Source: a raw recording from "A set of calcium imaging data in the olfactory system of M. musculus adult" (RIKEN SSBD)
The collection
In vivo two-photon GCaMP imaging of the adult mouse olfactory system (sensory neuron cell bodies, their axon terminals in glomeruli, and mitral/tufted cells), made to compare activity during nasal airflow and during odors at several dilutions.

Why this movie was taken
It is one of many recordings, not chosen for what it shows, and may be uneventful. It films mitral/tufted cells of the olfactory bulb (dendrites in glomeruli, inferred) with amyl acetate 1:1000 and periodic airflow, one artificial sniff per 0.6 s (all inferred from labels or signals); the same series has a continuous-airflow counterpart. GCaMP (variant not recorded) brightens when calcium rises. Both panels show the same 509 x 24 µm strip. Top: fluorescence, gray. Bottom: dF/F against the mean of 41-46 s, blurred 4 µm: black no change, red +30%, yellow +80%, white +150% or more, blue -25%, cyan -50%. 188 frames, 0.106 s apart, each the mean of 3 scans, cover 41.0-60.8 s of a 315 s recording. Stimulus times are not recorded; onset of the first of six presentations is inferred at about 48 s. No motion or bleaching correction; detector offset not subtracted.

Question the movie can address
Does fluorescence change during periodic airflow and around the inferred odor onset, and if so when and where along the strip?

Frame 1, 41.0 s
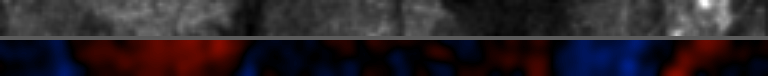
Mitral and tufted cells, the output neurons of the olfactory bulb, each send an apical dendrite into one glomerulus. There it receives glutamate from sensory axons that carry a single odorant receptor type. Periglomerular and granule cells inhibit them, so their calcium can rise or fall. The patches of GCaMP-filled neuropil, roughly 30 to 90 µm across, are probably dendritic tufts in separate glomeruli, and the dark gaps are probably boundaries, vessels or unlabelled tissue. In other work, sensory neurons also respond to the mechanical force of airflow, and sniffing without odor makes bulb output cells oscillate glomerulus by glomerulus (PMC12506969). The recording asks how each glomerulus behaves under pulsed air, and what amyl acetate adds once it arrives.

Odor is not yet expected, and the tufts are already out of step with one another. Most of the first broad glomerular patch sits about 9% above its own pre-odor average and its outer end slightly below, while the patch between the wide dark gap and the brightest neuropil sits about 8% below. The middle neuropil is at its mean. These offsets could reflect different phases of the sniff cycle, or slow spontaneous activity; one frame cannot separate them. The narrow rise flanking the brightest patch could partly be tissue movement. That patch's high resting fluorescence may reflect indicator level as much as calcium.

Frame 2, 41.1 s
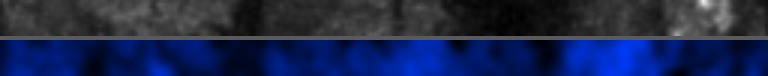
Nearly every glomerular patch falls together. Within 0.1 s the first broad patch goes from above its pre-odor mean to about 10% below it, the middle neuropil drops from its mean to roughly 10% below, and the patch beyond the wide dark gap sinks further, to about 19% below, and remains among the lowest. The brightest neuropil joins the drop, passing from modestly above its mean to about 8% below.

A shared drop would fit the trough between airflow pulses, when sensory axons release less glutamate and the tufts clear calcium, perhaps helped by periglomerular inhibition. However, the fall is steep for GCaMP, whose decay usually takes a few hundred milliseconds in other work. A small shift in focus with breathing or heartbeat could dim the whole strip at once, so one step cannot establish neural silencing. Recurrence every 0.6 s would link it to the airflow, though not exclude pulse-driven movement. The speed makes slow spontaneous activity a weaker explanation for the first patch's earlier elevation.

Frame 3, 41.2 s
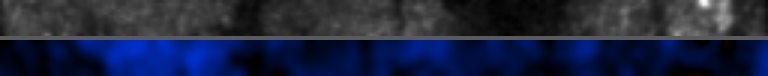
The glomerular tufts now diverge. The patch beyond the wide dark gap climbs from among the lowest to only slightly below its pre-odor mean, and the middle neuropil partly recovers. Meanwhile most of the first broad patch falls further, to roughly 15% below, while its outer end returns close to the mean. That patch may therefore contain two glomeruli, or tufts with different timing.

Opposite changes 0.1 s apart weaken the earlier idea of one shared trough, and a uniform focus shift cannot explain them, though uneven tissue movement still could. The recovering tufts may be receiving fresh glutamate from airflow-driven sensory axons, since GCaMP can rise this quickly. The falling tufts may be clearing calcium later in their own cycle, or be under stronger periglomerular inhibition. In other work, mitral and tufted cells fire at different sniff phases, which fits this staggering, but less than one 0.6 s cycle has passed, so a fixed phase remains a guess.

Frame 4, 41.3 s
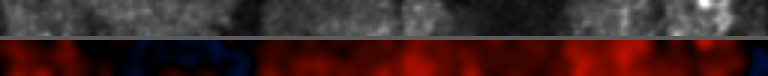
Calcium now probably rises in nearly all the glomerular tufts, as a volley of sensory-axon glutamate would produce. The middle neuropil goes from slightly below its pre-odor mean to roughly 8% above, and the patch beyond the wide dark gap climbs further, to about 18%. The first broad patch also turns upward, but from its deeper trough most of it only regains its mean, while its outer end goes above.

This reversal within 0.1 s makes lasting periglomerular inhibition of that patch less likely; a later phase in a shared cycle fits better, and the outer end's lead again suggests a separate glomerulus. With odor not yet expected, pulsed airflow is the likely drive. However, the wide dark gap brightens modestly too, so scattered or out-of-focus light from active dendrites, or a focus shift, probably adds a shared component. Return to the trough near 41.7 to 41.8 s would support pulse locking.

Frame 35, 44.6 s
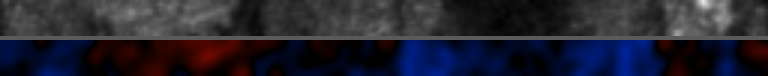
The glomeruli keep cycling about their pre-odor means every 0.60 s, with no sustained rise or fall after several more airflow pulses. The current pattern resembles the one at 41.0 s, nearly opposite to 41.3 s: the main part of the first broad patch is modestly above its mean, its outer end and the patch beyond the wide dark gap are below, and the middle neuropil is near its mean. That 3.6 s separation equals six 0.6 s sniffs, which supports airflow locking and weakens slow spontaneous activity. The paired recording under continuous airflow lacks this rhythm before odor, so heartbeat or spontaneous cycling is an unlikely source.

The order of activity also recurs. The patch beyond the gap was raised at 44.3 to 44.4 s, whereas the main first patch peaked at 44.5 s, roughly 20% above its mean. Its tufts probably receive sensory input later, or are briefly delayed by inhibition. Its outer end peaked slightly earlier and only weakly, again suggesting a separate glomerulus. However, the steep fall to 44.6 s and the gap's parallel dimming leave room for pulse-driven movement.

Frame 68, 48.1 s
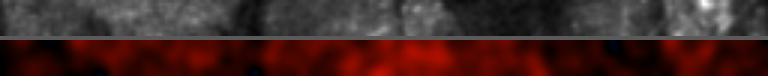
The glomeruli are still driven by airflow pulses, and no odor response clearly separates from that rhythm at the inferred onset. Nearly all the tufts now sit above their pre-odor means, but 0.3 s ago they were all below. The middle neuropil and the patch beyond the wide dark gap recovered first, while the main first patch stayed low about 0.1 s longer. The patch beyond the gap is already falling back toward its mean as the first patch stays raised. That order matches the earlier cycles, so glomerulus-specific delays in sensory drive or inhibition remain a good explanation.

The small glomerular patch at the gap's near edge swings most, from about 20% below its mean to roughly 25% above. Amyl acetate could be adding to this pulse, but the same patch reached that height at 41.4 and 43.2 s, before odor was expected. The gap itself brightens too, so scattered fluorescence or movement probably contributes. An odor effect would need larger peaks, or troughs that no longer return below the mean, over the next few sniffs.

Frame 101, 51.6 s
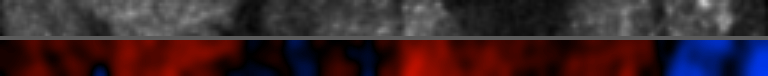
Amyl acetate has probably just driven a strong calcium response in several glomeruli, and two of them are left in an undershoot. The middle neuropil responds first, from 48.9 s, and reaches at least 140% above its pre-odor mean. The brightest neuropil and the tissue beside it approach 100%, and the patch beyond the wide gap about 50%, all by 49.1 to 49.2 s. The outer end of the first patch peaks later, near 49.4 to 49.6 s at about 125%, and decays most slowly, so it is a separate glomerulus. The others dip and peak again at 49.8 to 49.9 s, as two volleys of sensory glutamate would produce.

Neighbours behave oppositely. The main first patch and the small near-edge patch average about 10 to 15% below their means and lose most of their airflow peaks from 48.9 to 50.2 s. Lateral inhibition, weaker sensory drive or a change in airflow at the odor valve could explain this.

After the second peak, the middle neuropil falls to a flat 25% below its mean from 50.7 to 51.2 s, without its sniff rhythm, then returns abruptly to its mean. The brightest neuropil dips to about 28% below and is still about 12% below at 51.6 s. Periglomerular feedback, reduced sensory release or after-hyperpolarization could cause these undershoots; they differ between glomeruli, so focus drift alone is unlikely.

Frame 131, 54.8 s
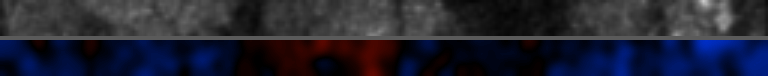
The middle neuropil has rebounded after its undershoot and held calcium above its pre-odor mean for nearly 3 s. From 52 s its tufts stay raised even in the troughs between airflow pulses, averaging about 17% above around 52.8 s and fading to about 7% by now, while neighbouring glomeruli still fall below their means each cycle. Its airflow swings are much shallower than before odor. Rebound firing after inhibition, lingering amyl acetate or recurrent excitation could sustain it; the sharp border at the next glomerulus makes a shared focus change less likely. A smaller rise follows the odor response under continuous airflow too, so airflow pulses are not required.

Most of the brightest neuropil stays below its mean throughout, averaging about 10% below, and its peaks barely reach the mean. One bright structure within it is less reduced and rises above its mean in part of most cycles, so processes there are not all affected equally. The dimmer tissue beside it also remains about 10% below; because it had responded strongly to the odor, it probably belongs to a responding glomerulus. The main first patch still cycles, but mostly peaks 5 to 12% above, lower than before odor, perhaps from lateral inhibition or adaptation. Peaks beyond the wide gap are nearly unchanged, arguing against a strip-wide loss.

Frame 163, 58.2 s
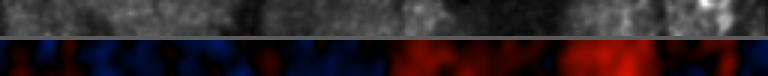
The middle neuropil has lost the raised calcium it held through whole cycles until about 54.7 s. Its troughs go below the pre-odor mean again from about 55.9 s; its tufts fall to roughly 11 to 13% below at 57.8 to 57.9 s, then only approach that mean at 58.2 s. The late excitation was therefore transient, as expected if a rebound had run down, residual odor had cleared or inhibition had caught up. Bleaching or slow focus drift could add to the small fall below the starting level, and odor offset is not recorded.

The brightest neuropil swings from about 18% below its mean to slightly above it by 58.2 s. Its peaks have crossed the mean in most cycles since about 55.2 s, and its cycle average has risen from about 11% to about 4% below, so the undershoot is easing. That fits relief of odor-driven inhibition or reduced sensory drive, but not proof without a repeat.

Airflow-like staggering continues: the patch beyond the wide gap rises first, to about 18% above its mean, with the small near-edge patch following, while the main first patch lags slightly below its mean. The gap's parallel brightening still suggests some scattered light or movement.

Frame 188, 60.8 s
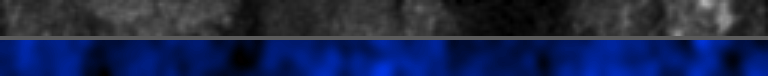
The glomeruli finish this stretch still cycling with the airflow, with no sustained odor excitation left. In this last pulse, tufts beyond the wide gap are raised first, the small near-edge patch peaks about 0.1 s later, and the main first patch rises last, reaching only about 3% above its mean after peaks of 7 to 11% in the preceding cycles. This recurring order still suggests glomerulus-specific delays in sensory input or inhibition. The low peaks leave adaptation or lateral inhibition possible; because tufts beyond the gap and in the small patch still swing almost as widely as before odor, a strip-wide loss of drive or focus is unlikely.

Nearly all the tufts then drop together to roughly 10 to 13% below their means within 0.1 s. That is a steep fall for GCaMP, and the gap dims too, so pulse-driven focus movement may add to a real trough.

The brightest neuropil is again below its mean for most of this cycle, averaging about 10% below, so its recovery is incomplete or slow drift is lowering it. Airflow-paced fluctuation is well supported here. The lasting offsets of 4 to 10% below the pre-odor mean in several patches are too small to assign to amyl acetate rather than bleaching or drift.

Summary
Sensory axons excite mitral/tufted dendrites within glomeruli, while local interneurons limit the response. Before odor, tuft calcium rises and falls every 0.60 s with airflow, by about 9 to 20% each way. Tufts in the main first patch peak about 0.09 s after those beyond the wide gap in every cycle measured, which suggests glomerulus-specific delays.

From 48.9 s, amyl acetate probably excites the middle neuropil (at least 140% above its mean), the brightest neuropil and the tissue beside it (90 to 100%), the patch beyond the gap (about 50%) and the outer end of the first patch (about 125%, peaking 0.2 to 0.4 s later and decaying most slowly). Most dip near 49.5 to 49.7 s and peak again at 49.8 to 49.9 s. Meanwhile the main first patch and the small near-edge patch average 10 to 15% below their means.

The middle and brightest neuropil then undershoot by about 25%. The middle neuropil rebounds to about 17% above its mean around 52.8 s and fades by about 56 s; the brightest recovers slowly and incompletely. The patch beyond the gap soon returns to ordinary cycling.

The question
Yes: fluorescence changes with periodic airflow and around the inferred odor onset. All glomerular patches follow airflow throughout, though the rhythm nearly vanishes in the middle neuropil during its undershoot. The paired continuous-airflow recording lacks the rhythm before odor, so it depends on air pulses rather than heartbeat. Sideways movement is under about 0.2 µm; focus movement is not excluded.

The odor-time response runs from 48.9 to about 50.2 s, and to about 51.2 s at the outer end, starting roughly 0.9 s after the inferred onset. The same glomeruli respond under continuous airflow, which supports odor as the cause, but stimulus times are missing and this movie covers only the first presentation.

The wide gap cycles with the small patch beside it and, during the response, does not follow the strongly excited middle patch. Its signal is probably mostly out-of-focus or scattered fluorescence from nearby neuropil.

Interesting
1. The large response has two peaks about 0.6 to 0.8 s apart, so odor drive probably arrived in two volleys. Two similarly spaced peaks with a clear dip also occur under continuous airflow, so sniff pulses of air are not required. The odor itself may be pulsed in both, or the circuit may rebound. Recording valve timing and changing the odor-pulse interval would decide.

2. The undershoot and rebound differ by glomerulus. The middle neuropil lies flat at 25% below its mean without a sniff rhythm, recovers within about 0.2 s and overshoots; the brightest stays low for seconds. In other work, suppressed calcium in these cells nearly always came with reduced glutamate input (PMC8059884), so reduced sensory release is as plausible as direct inhibition or after-hyperpolarization. Both phases also follow odor under continuous airflow. Imaging glutamate in the same glomeruli and blocking GABA receptors would separate these mechanisms.

3. Unresponsive glomeruli lose most of their airflow peaks while neighbours respond, a drop not seen in them under continuous airflow. Lateral inhibition may act on airflow-driven activity, or the odor valve may have weakened the pulse. Recording nasal pressure, and presenting a blank valve opening, would test this.

